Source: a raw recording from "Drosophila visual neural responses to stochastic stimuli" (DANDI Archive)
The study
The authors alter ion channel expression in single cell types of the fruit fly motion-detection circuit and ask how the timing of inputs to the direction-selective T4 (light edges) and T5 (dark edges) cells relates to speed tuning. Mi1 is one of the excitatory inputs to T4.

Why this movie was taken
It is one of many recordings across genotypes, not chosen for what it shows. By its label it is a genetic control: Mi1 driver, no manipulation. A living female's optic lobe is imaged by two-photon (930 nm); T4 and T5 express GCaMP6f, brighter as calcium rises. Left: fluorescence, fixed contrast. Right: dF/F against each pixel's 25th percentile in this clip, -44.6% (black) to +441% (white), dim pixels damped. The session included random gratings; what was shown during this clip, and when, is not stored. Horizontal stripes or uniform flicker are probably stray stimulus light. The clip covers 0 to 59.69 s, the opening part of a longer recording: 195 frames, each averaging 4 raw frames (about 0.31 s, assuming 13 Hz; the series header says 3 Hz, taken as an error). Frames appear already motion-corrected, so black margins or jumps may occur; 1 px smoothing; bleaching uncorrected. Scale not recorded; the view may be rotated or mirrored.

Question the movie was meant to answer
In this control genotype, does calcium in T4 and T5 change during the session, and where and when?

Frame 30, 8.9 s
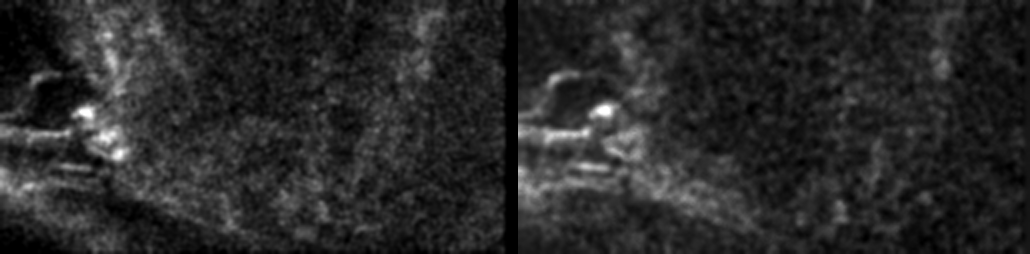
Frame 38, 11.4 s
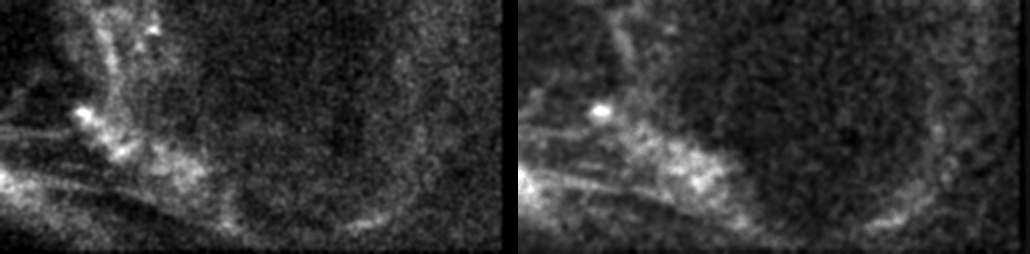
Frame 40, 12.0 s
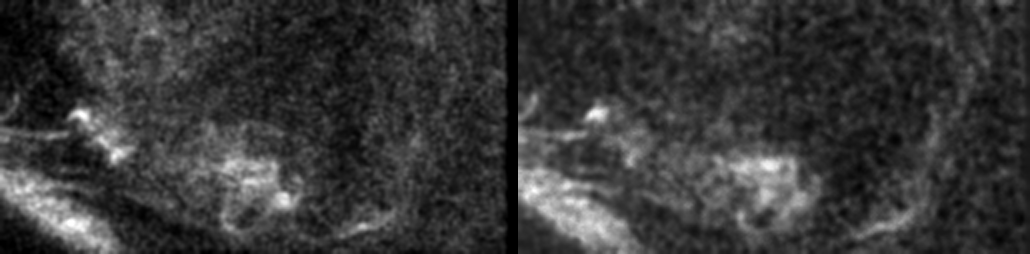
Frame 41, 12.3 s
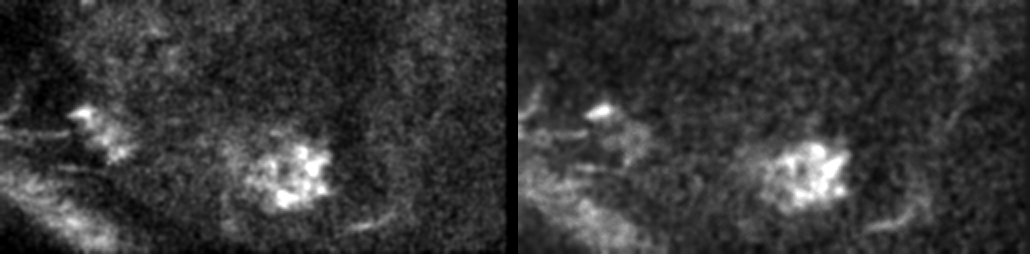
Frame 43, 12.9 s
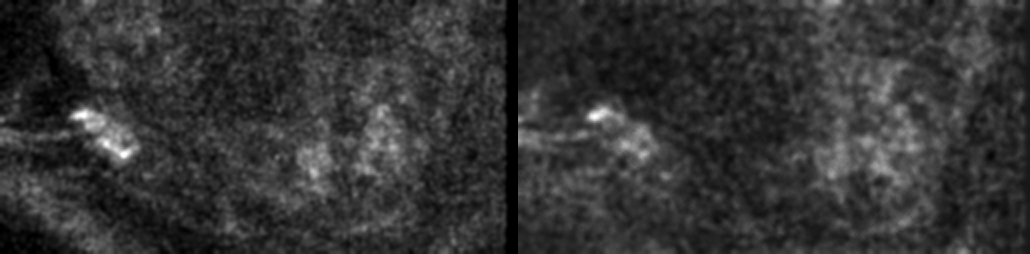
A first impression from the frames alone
A persistent signal lasting as long as the scene stays bright. Seen: this group stays raised from about 8.3 to 23.7 s and again from 36.3 to about 44 s with nearly constant outline, while most groups flash for a second or less. In the second epoch it decays from about 41 to 45 s, before the light falls at 47 s, whereas in the first it lasts until the dimming begins. Known: T4 and T5 usually respond transiently to edges. Inference: it may have tonic luminance drive, a stationary contrast in its receptive field, or a lasting focal offset; the early decay in the second epoch suggests adaptation or a dependence on the preceding motion direction.

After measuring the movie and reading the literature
One motion-detector patch stays active in light
In one fly, a small patch of labelled motion-detecting cells stayed active for about 15 seconds in one bright period and faded over about 8 seconds in the next, while most active places flashed for about a second; none of three other control flies that could be tested showed this, and the cause is untested.

The tests that would identify the cause could not be run: there is no stimulus log, receptive-field map, reference fluorophore or cell identification. What follows is a solid observation with an untested explanation, in one group of one fly.

T4 and T5 cells are expected to signal moving edges. Most of this field behaves so: where a place becomes active, its longest bout has a median of 0.9 s. A tip and ring-shaped group at the neuropil border, joined by a strand, behaves differently. It reaches half height at 8.6 s, holds a level signal to about 21 s and is down by half at 24.3 s. It returns at 36.3 s and has faded by half at 44.6 s. Thus 1 of 2 lit periods gives a plateau and 1 of 2 a decay.

Stray light in a tissue-free corner serves as a light monitor. After subtracting it the group stands 258 and 214 units above its later dark level, while central neuropil hardly changes. Stray light is about fivefold too small, and shifting the image cannot produce the rise. Tip, body and strand fluctuate together while neighbours do not, so I infer one neuron or a small bundle. A very local axial shift remains possible, and averaging could blend rapid repeated events.

Light alone is a poor account. The first rise leads the stray-light half-rise by 2.8 s and the second lags it by 0.9 s. Tip and strand begin falling before the light does, the second bout decays under steady light (tau about 6 s), and the group is already raised in the opening dark period. Nor is the group wholly alone: smaller left-field regions are also light-sustained, and nearby regions decay slowly in the second period.

With the same measure, 26 of 1682 blocks are up through both lit windows here and none in 3 of 3 testable controls, whose longest bouts are 2.5 to 6.8 s. Imaging planes are not matched, so this is weak evidence of rarity. The CT1-RNAi fly has bouts to 11 s but no such block.

I favour a stationary luminance border on the excitatory flank of the receptive field, at about 0.40. T5 voltage shows position-dependent plateaus, though to flashes of 40-160 ms. Unseen motion is a live rival, since T4/T5 calcium plateaus during continued motion. Control T4/T5 hardly respond to full-field flashes, which weakens tonic luminance drive.

The source paper could not be opened and the record does not mention the effect. If the scene was truly static, a 15 s plateau would be the new part; that is not shown. Static edges at known positions, and light steps after different motion directions, would decide it.

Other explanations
1. Tonic full-field luminance drive with variable adaptation, 0.20. For: raised in 2 of 2 lit periods; half-off 0.9 s after the light in period 1. Against: half-on leads by 2.8 s in period 1; decays under steady light in period 2; 0 of 3 controls; control T4/T5 hardly respond to full-field flashes (PMC13211874).

2. Slow decay after the preceding motion, perhaps dependent on direction, 0.14. For: period 2 and nearby left-field regions decay slowly; slow decay also in the CT1-RNAi fly. Against: period 1 is flat for 7 s, then falls within about 4 s near dimming. Motion direction was not measured.

3. Continuing motion in this receptive field, 0.14. For: stimulus unknown; T4/T5 calcium plateaus during continued grating motion (PMC10522332); left-field neighbours are also partly raised. Against: most of the field is quiet then.

4. A non-T4/T5 or unhealthy labelled cell, 0.08. For: bright isolated process in one fly; elevated in the opening dark. Against: it switches twice and returns to a low level.

5. Optical artefact, 0.04. Stray light, lateral motion and saturation are measured and too small; neuropil above the group varies by only about 10% between later quiet periods. A very local axial shift is not excluded.

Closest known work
Nearest opened: PMC10522332. T4/T5 calcium rises to a plateau for the whole of preferred grating motion. Same: long calcium plateau in these cells. Differs: motion is present throughout.
PMC6917495 (opened): T5 voltage, plateau-like on the leading side and decaying on the trailing side for long bar flashes. Same: holding to a non-moving stimulus that depends on position. Differs: voltage, 40-160 ms, OFF cells.
PMC13211874 (opened): control T4/T5 hardly respond to full-field flashes; blocking C2 or C3 unmasks T4 ON responses; Mi1, C2 and C3 have sustained ON plateaus. Differs: control terminals there show almost none.
PMC11450186 (opened): T4/T5 contrast responses are largely luminance-invariant; no test of tonic plateaus in the passages read.
PMC8371135 (opened): sustained Tm9 responses in the OFF pathway.
PMC5582866 (opened): the searched words returned only references.
PMC8967382 (abstract only): luminance information reaches both pathways.
Left as new, if the scene was static: a plateau of about 15 s in 1 group of 1 normal fly, with unequal holding in 2 periods.

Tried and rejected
Rejected as causes: stray light (subtracted; about fivefold too small), lateral motion, saturation, bleaching (dark level falls only from 184 to 163).

Could processing produce it? The display conversion was inverted and the change panel was not used for the numbers. Averaging four frames (0.31 s) and smoothing cannot join bouts seconds apart, but could merge rapid repeated events into an apparent plateau. If the header's 3 Hz were true, all durations would be about 4.3 times longer. The excerpt is 780 of 12762 raw frames, so recurrence later is untested. One plane cannot separate overlapping cells.

Discarded: light-sustained maps from 15982302 (motion) and the left margin of 15982665 (jumps, black edge). The CT1-RNAi slow signal is spread over the lower-left field and gives 0 blocks in both windows. A first map script failed and was redone. Searches for static or tonic T4/T5 calcium found no direct report.

